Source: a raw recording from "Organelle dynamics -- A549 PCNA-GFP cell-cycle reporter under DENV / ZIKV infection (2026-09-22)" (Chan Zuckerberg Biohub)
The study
Live A549 human lung adenocarcinoma cells, endogenously tagged with PCNA-GFP, were left uninfected or infected with Dengue or Zika virus at MOI 5 (70,000 cells seeded per well) and imaged in 3D on the mantis correlative label-free and light-sheet microscope. The collection follows organelle and cell-cycle dynamics; 28 fields were filmed per condition with this marker.

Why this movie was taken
It is one field of the uninfected control, well C2, for comparison with the Dengue (C3) and Zika (C4) wells. Left panel: fluorescence, white = PCNA, a reporter of S-phase DNA replication foci. Right panel: label-free phase of the same field, one plane. No channel reports infection. There are 91 frames, 30 min apart, from 3 h to 48 h after the other wells were infected; 0.227 µm per pixel. Fluorescence is a projection that may not span the whole cell depth, reduced in size, with fixed contrast and gamma 0.55, so the brightest parts can saturate. Bleaching, drift and focus were not corrected. Fields of one well can overlap and are not independent replicates. The field was not chosen for what it shows and may be uneventful.

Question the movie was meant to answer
How do PCNA signal, cell-cycle state and cell appearance behave over time in cells without virus?

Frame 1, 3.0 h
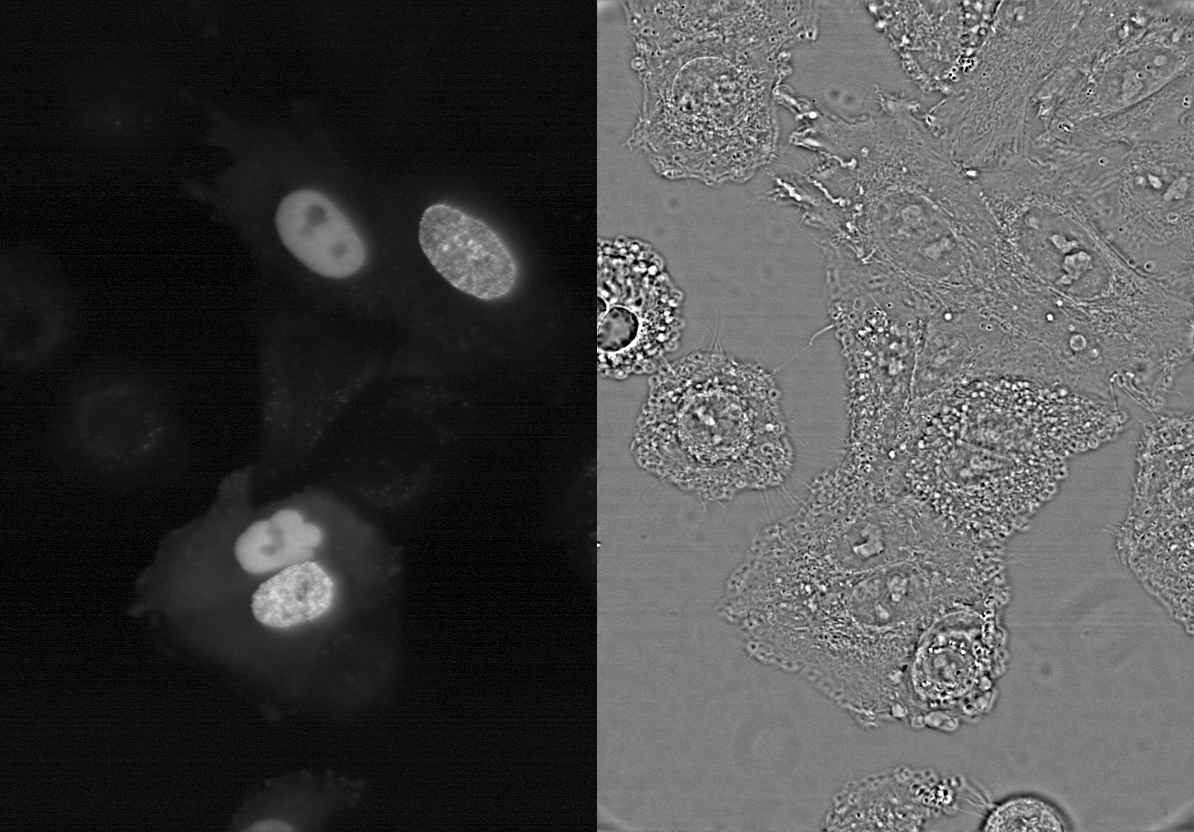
These A549 cells, a lung adenocarcinoma line, are cycling asynchronously, and PCNA-GFP shows where some of them stand. PCNA is the sliding clamp that holds DNA polymerase on its template. Known from other work, it is diffuse in the nucleus and excluded from nucleoli in G1 and G2, gathers into replication foci in S phase, and spreads through the cell when the nuclear envelope breaks down at mitosis. The experiment asks how this cycle and cell appearance run over 45 h without virus, as a baseline for the Dengue and Zika wells.

Two nuclei are now replicating: the upper one carries fine foci throughout and along its rim, perhaps toward mid S, and one of the lower pair is densely speckled, probably earlier. Their neighbours hold smooth PCNA around dark nucleoli, so they are in G1 or G2, which one frame cannot separate. The lower pair differ in phase though they lie side by side, which favours two cells over one binucleate cell; the smooth nucleus is also lobed.

Most other cells have intact nuclei in phase but almost no nuclear PCNA, probably because they are untagged or express little, though quiescence is possible. Most are spread and attached; a vacuole-filled round cell at the left edge looks stressed.

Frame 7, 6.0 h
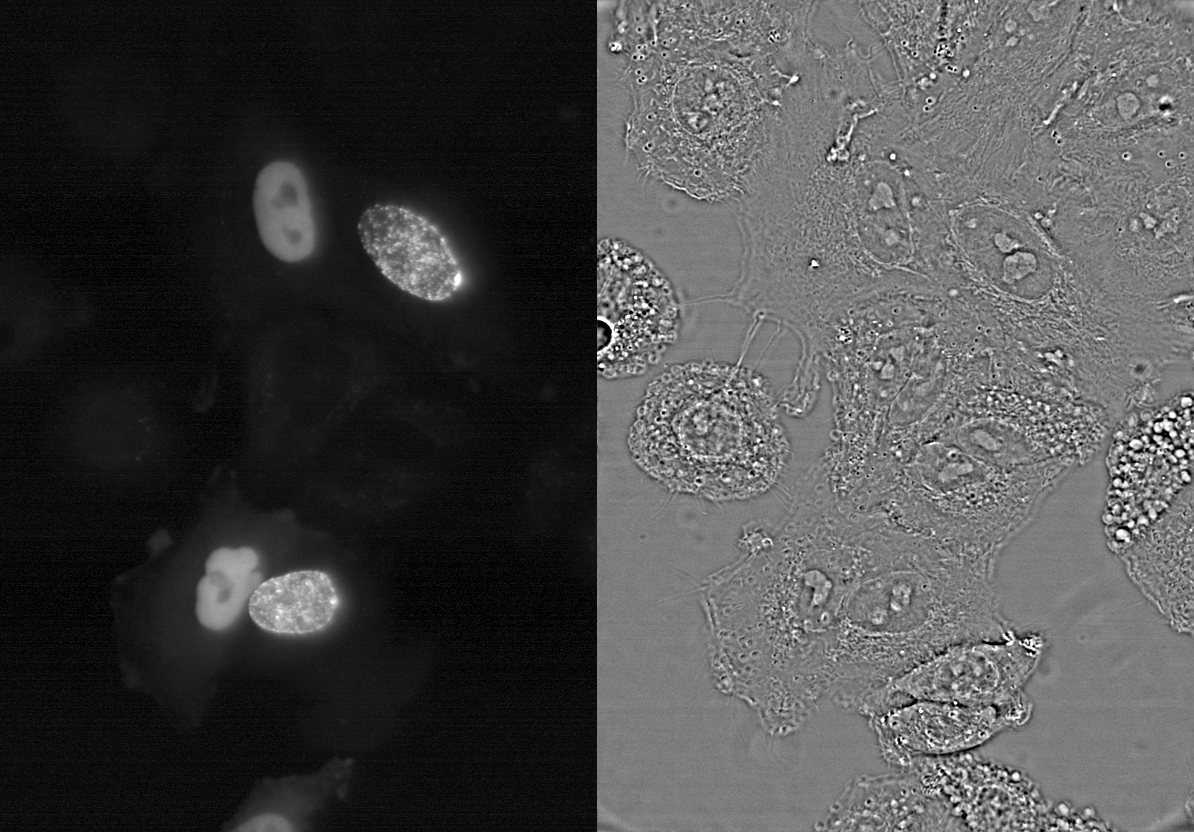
The upper replicating nucleus is moving through S phase: its fine PCNA foci persist until about 5 h, marking the rim more clearly, then give way to fewer, coarser foci, with an intense cluster at one end from 5.5 h. This fits mid-to-late S, when, from other work, compact heterochromatin replicates in large clusters. The lower replicating nucleus stays densely speckled and gains a small bright edge focus by 6 h, so it may trail.

The two smooth nuclei show no foci and remain in G1 or G2. The lobed nucleus shifts around its replicating neighbour but stays out of step, further favouring two cells.

PCNA-dark cells are dividing around them. A cell at the right edge is a smooth ball at 4 h and two bleb-covered bodies by 4.5 h; another at the bottom edge, round at 3 h, is blebbing by 3.5–4 h, probably also after division. Beside the tagged pair, a rounded, PCNA-dark cell becomes two apposed bodies by 4.5–5 h, which flatten into two nucleated cells by 6 h. This is probably a third division, but no metaphase plate is visible, so two overlapping cells spreading apart remain possible.

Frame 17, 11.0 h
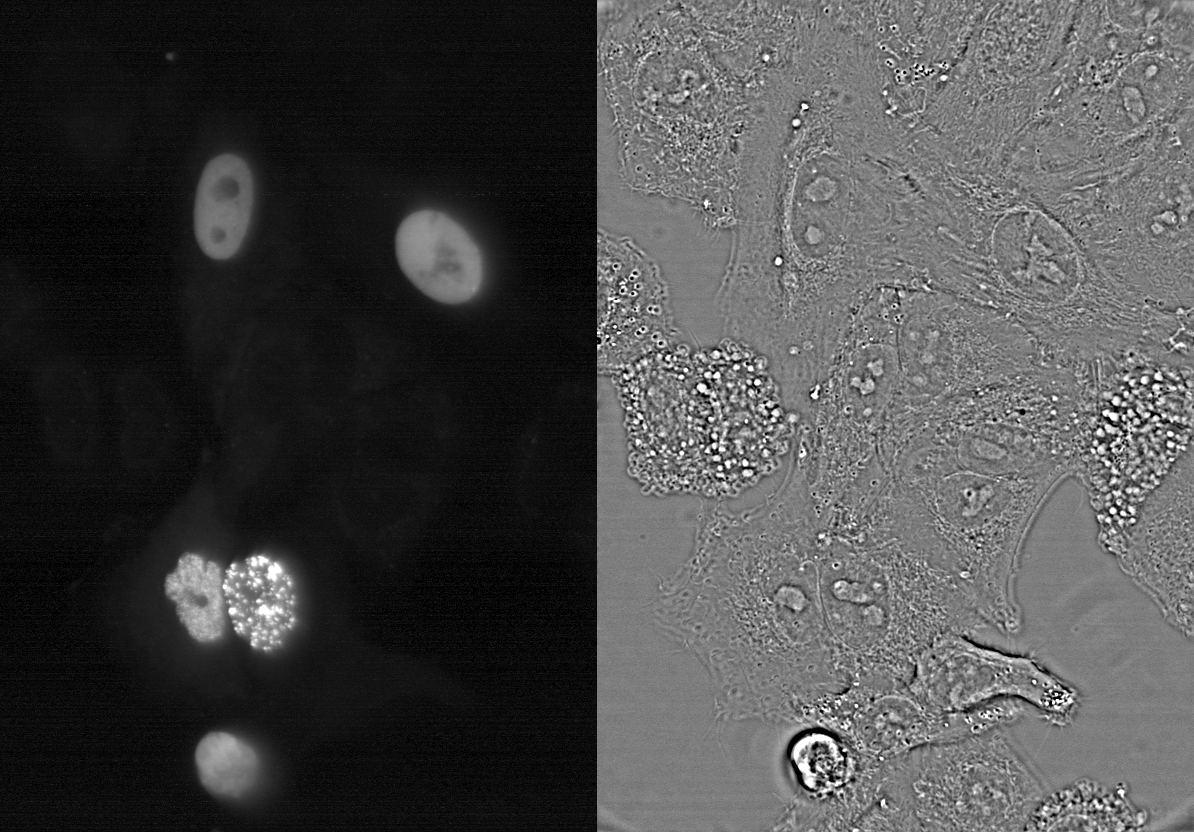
The three tagged nuclei now show successive stages of S phase. The upper replicating nucleus finishes: its foci are coarse at 7.5 h but nearly gone by 8.5 h, leaving diffuse PCNA around dark nucleoli, so clamps have left the finished DNA and the cell is in G2. The lobed nucleus, previously G1 or G2, was in G1: foci fill it by 7 h and become a finer, denser texture, as it enters S. Its neighbour changes from fine speckles to large, separate clusters by 11 h, reaching late S, probably in heterochromatin. The upper-left nucleus remains unresolved.

The weakly labelled round cell in the left gap divides: it contracts into a paired, cleaving shape at 7.5 h, then re-spreads by 8.5 h with two faint nuclei side by side. The tagged cell at the bottom edge retracts and becomes a compact, refractile ball with PCNA throughout; this could be mitotic rounding or death, and no chromosomes are resolved.

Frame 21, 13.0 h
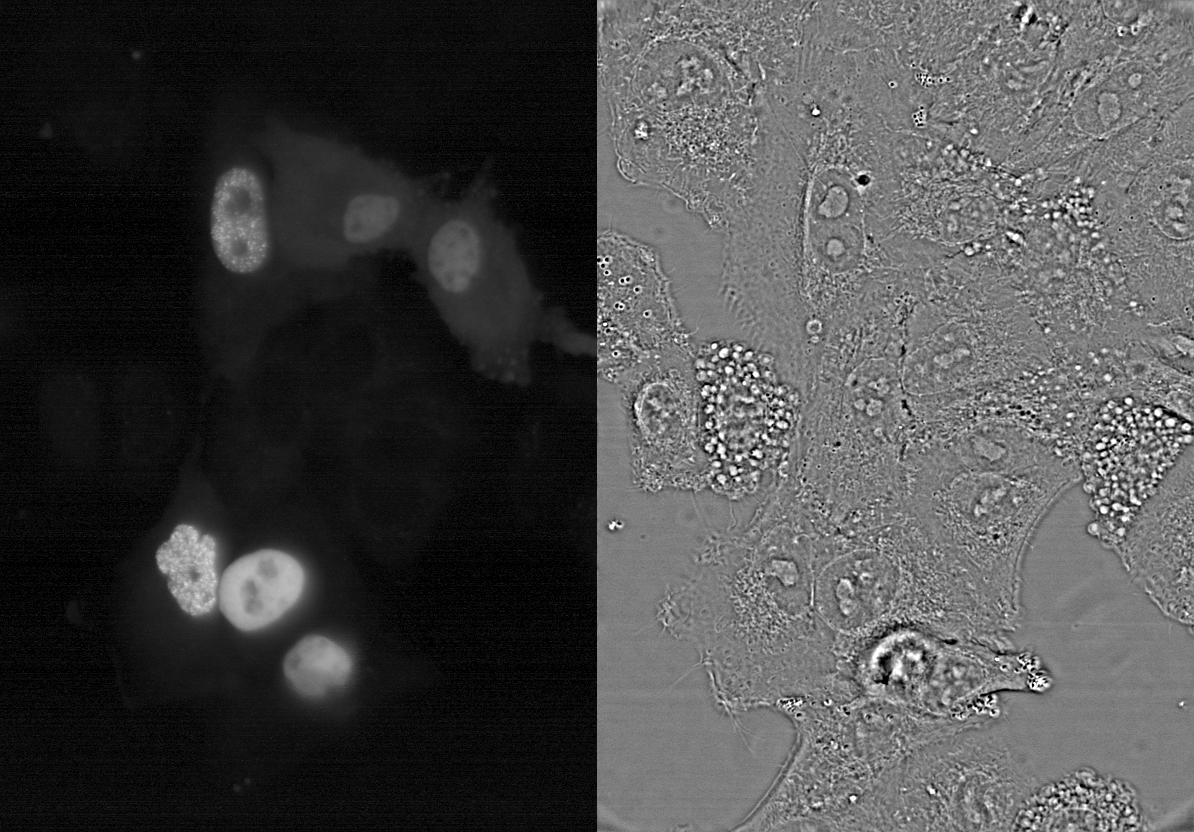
The cell that left S phase at about 8.5 h now completes mitosis, which confirms it was in G2, for about 3.5 h. Its nucleus becomes indented at 11.5 h. By 12 h the cell has rounded and PCNA fills it evenly, as expected after envelope breakdown, except along a thin line that matches a metaphase-like plate in phase, whose packed chromosomes hold no clamps. By 12.5 h there are two daughters, already concentrating PCNA in new nuclei, probably by re-import, though much remains cytoplasmic: one has flattened, while its sister is still covered in blebs and spreads by 13 h. A PCNA-dark neighbour at the top rounds with a similar plate at 11.5 h and is blebbing by 12 h.

Late S ends abruptly in the lower pair: the large clusters shrink to a few peripheral foci within 30 min, then vanish, leaving a smooth G2 nucleus. The lobed nucleus is still replicating. Foci appear in the upper-left nucleus only at 13 h, so it was in G1 and is entering S.

The bottom ball moves inward over its neighbours, staying compact and partly out of the focal plane, with one PCNA-filled body and no division. Mitosis is therefore less likely than a detached, perhaps dying, cell.

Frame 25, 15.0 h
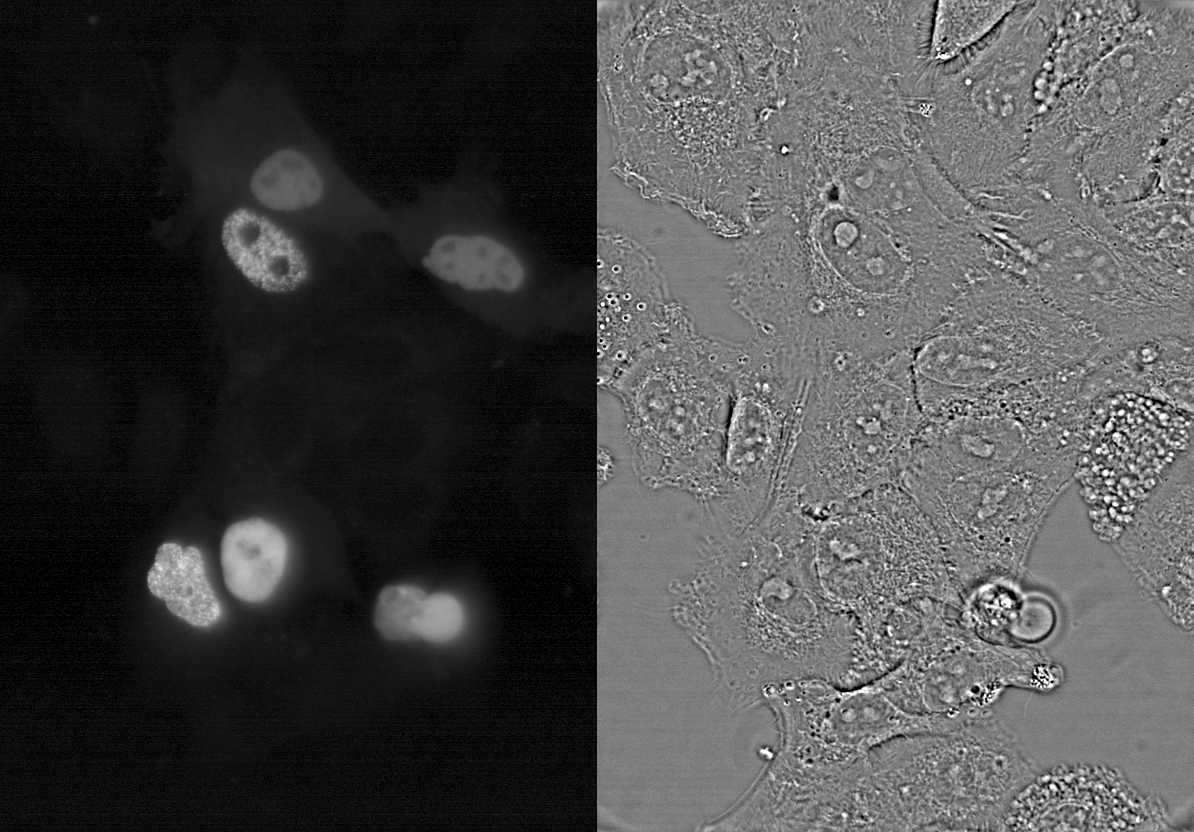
The two daughters born at about 12.5 h are settling into early G1. Their nuclei enlarge, nucleoli stand out as PCNA-poor areas, and no foci form; cytoplasmic PCNA dims relative to the nuclei, fitting continued import, though spreading and thinning of the cells would also dim it.

The upper-left nucleus is now firmly in S phase, its foci filling the nucleoplasm around two large nucleoli. The lobed nucleus is still replicating after about 8 h, with some brighter rim foci that may herald later S. Its smooth neighbour stays in G2, with its nucleus intact.

The bottom ball is probably dying. It wanders, then by 15 h splits into a granular body and a clear, PCNA-filled sphere. That asymmetry suggests a giant bleb rather than a daughter, and the retained PCNA suggests the membrane still holds.

In the left gap, the bumpy covering over one recently divided cell's nucleus disappears between 14 and 14.5 h, leaving a smoother nucleated cell; blebs may have retracted, or an overlying cell detached.

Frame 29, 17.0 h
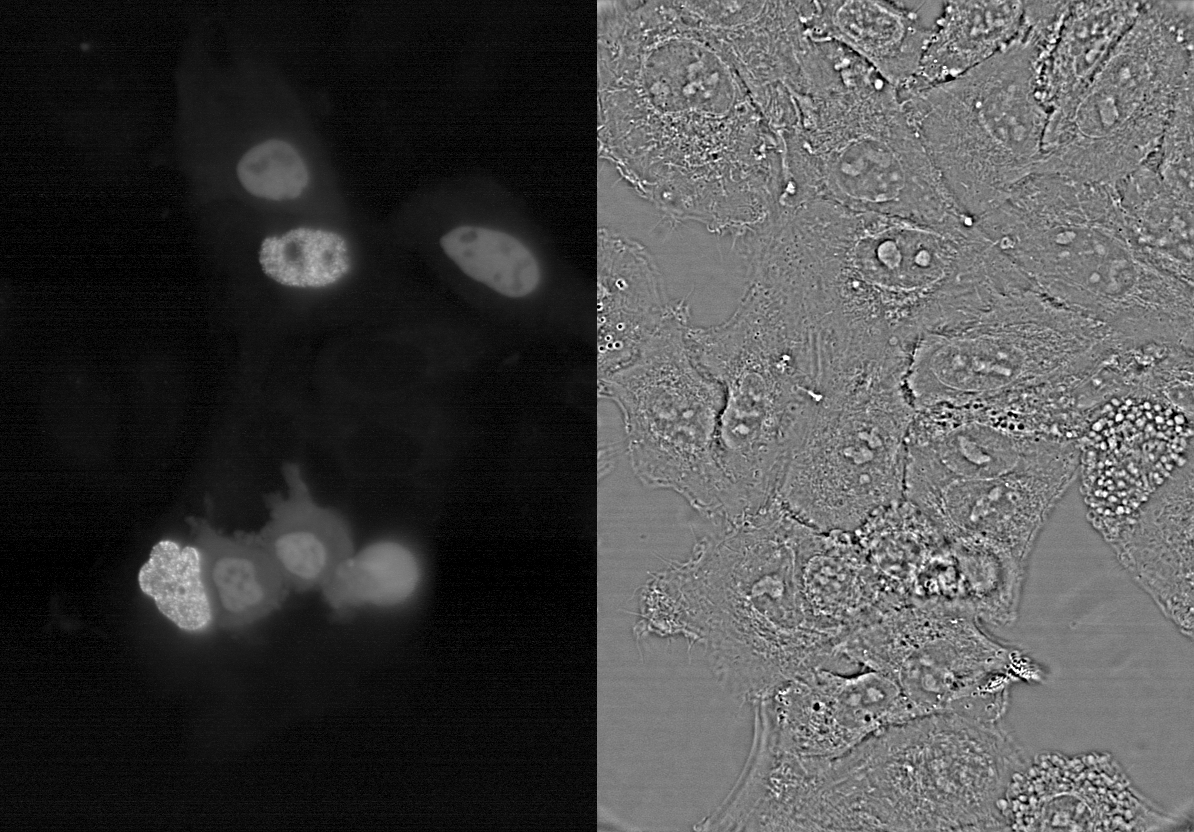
The second member of the lower pair now divides, about 4 h after its late-S clusters dispersed and 3 h after its last small foci vanished, so G2 is similar in the two cells followed here. Its bright nucleus is intact at 15 h; by 15.5 h the cell has rounded and blebbed, and PCNA, freed by envelope breakdown, is diluted through the whole cell. At 16 h a PCNA-poor line crosses it, fitting a metaphase plate, whose packed chromosomes hold no clamps. Two blebbing daughters have separated by 16.5 h, and by 17 h PCNA is gathering in their nuclei around dark nucleoli, probably by import, as they enter G1.

The lobed nucleus never rounds with its neighbour, which settles that they are two cells. After about 10 h of replication its rim and scattered foci brighten, suggesting mid S. The upper-left nucleus remains in S, its foci slightly coarser; the earlier daughters stay in G1 without foci.

The probably dying cell still keeps PCNA in its clear sphere, so that membrane has not ruptured.

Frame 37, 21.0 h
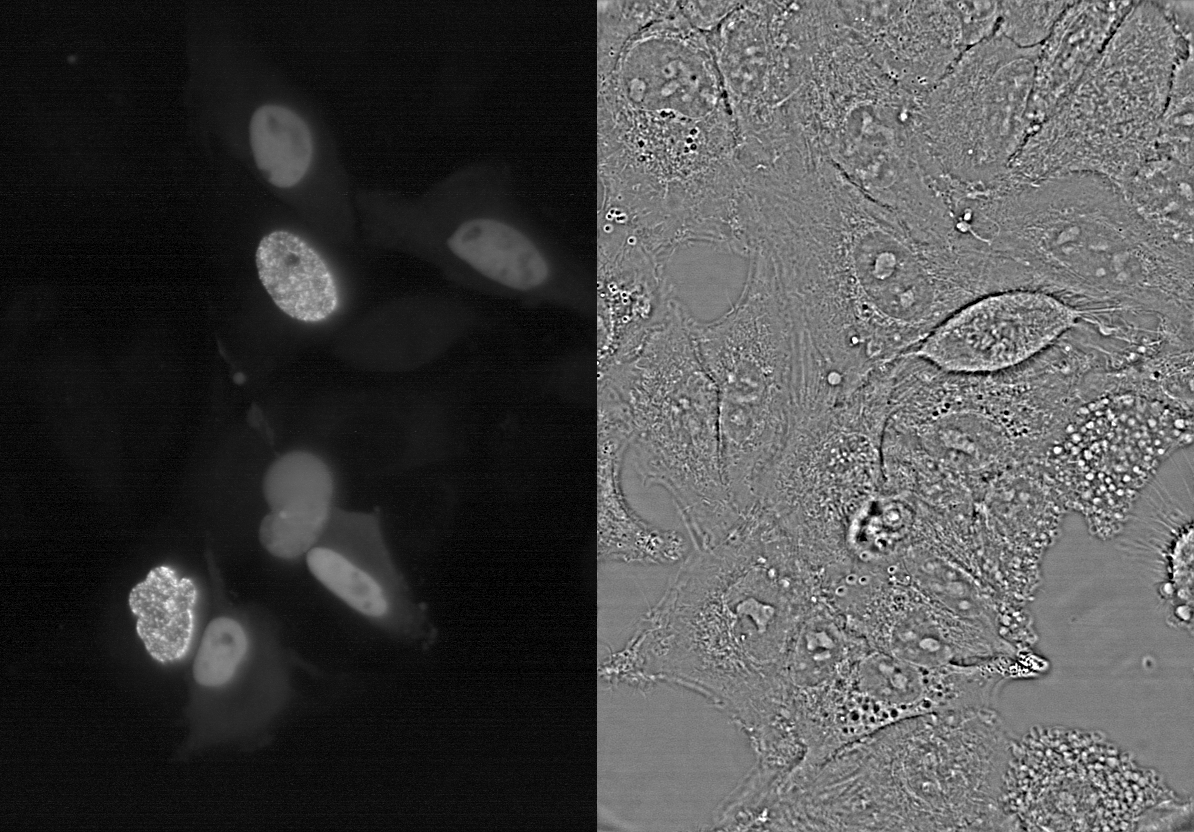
The two daughters born at 16.5 h complete their return to interphase as early G1 cells. Their nuclei regain smooth, concentrated PCNA around dark nucleoli while the cytoplasm dims, fitting continued import plus flattening. They migrate apart; one pulls in its long protrusion by 19.5 h. A trail of PCNA-containing fragments is left along that path, ending at the dying cell, so it could be torn retraction fibres from the daughter or material pulled from the dying cell. The 12.5 h daughters also remain without foci, about 8.5 h into G1.

The lobed nucleus is still replicating after about 14 h, far longer than its former neighbour could be followed. Its brighter rim and coarser patches suggest slow progress through mid S; replication stress or abnormal DNA content could explain this, but neither is measured. The upper-left nucleus, about 8 h into S, now has distinct rim foci.

Among weakly labelled cells, one rounds at 19.5 h and is blebbing and flattening by 20 h, probably having divided. Another contracts into a spindle by 21 h, with fibres still anchored, perhaps entering mitosis. The dying cell's PCNA is dimmer but still contained, so slow leakage is possible.

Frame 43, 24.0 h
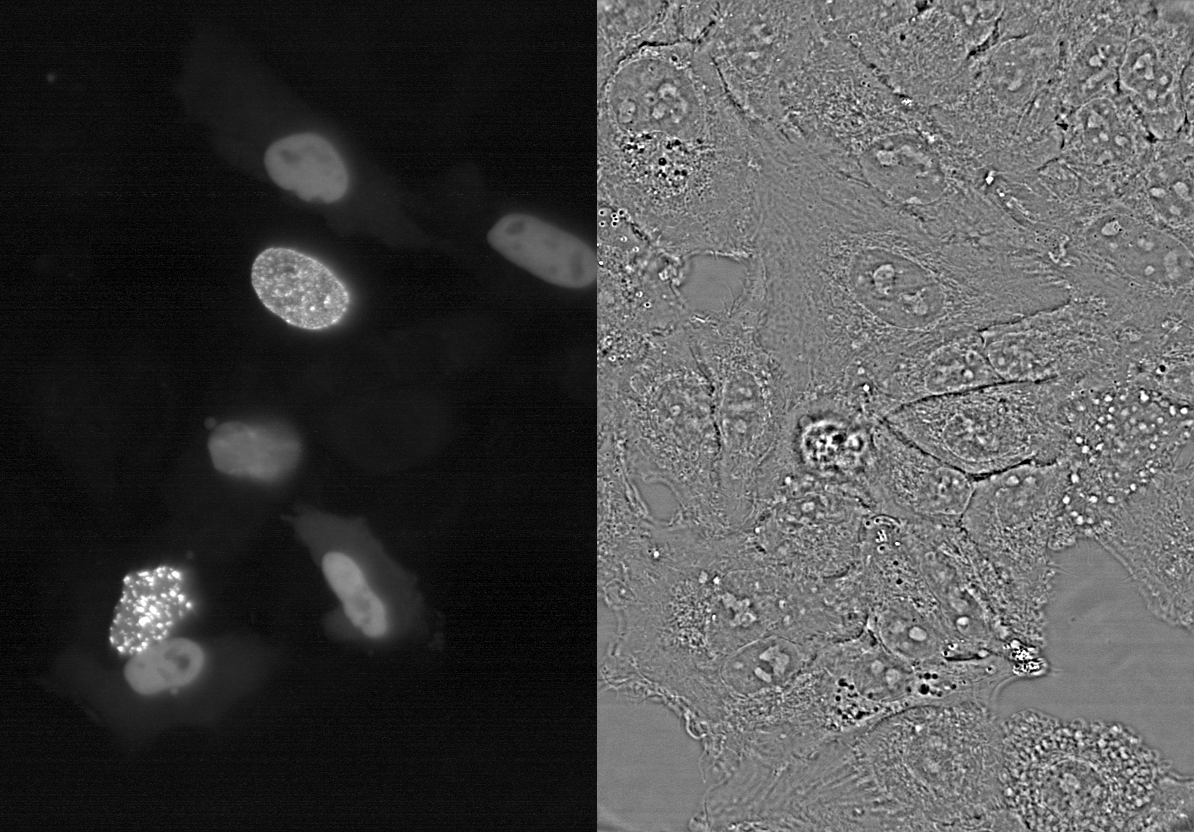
The lobed nucleus, slow but not arrested, reaches late S about 17 h after it entered S. An intense focus appears inside it at about 21.5–22 h, then its dense texture breaks into large, separate PCNA clusters by 24 h. Most early- and mid-replicating regions have probably finished, leaving clustered heterochromatin. The upper-left nucleus, 11 h into S, trails in mid S, with a bright rim and a few stronger internal foci.

The spindle-shaped cell was indeed entering mitosis: it is two round daughters at 21.5 h, flattened by 22 h and lying side by side with separate nuclei by 24 h. Two other weakly labelled cells round at 21.5 h and re-spread within 30 min, probably also dividing.

All four tagged daughters remain without foci, the older pair 11.5 h into G1. In the dying cell, the clear sphere collapses into the granular body by 23.5 h; the dimmer remnant still holds some PCNA, so the bleb may have been reabsorbed or have partly leaked.

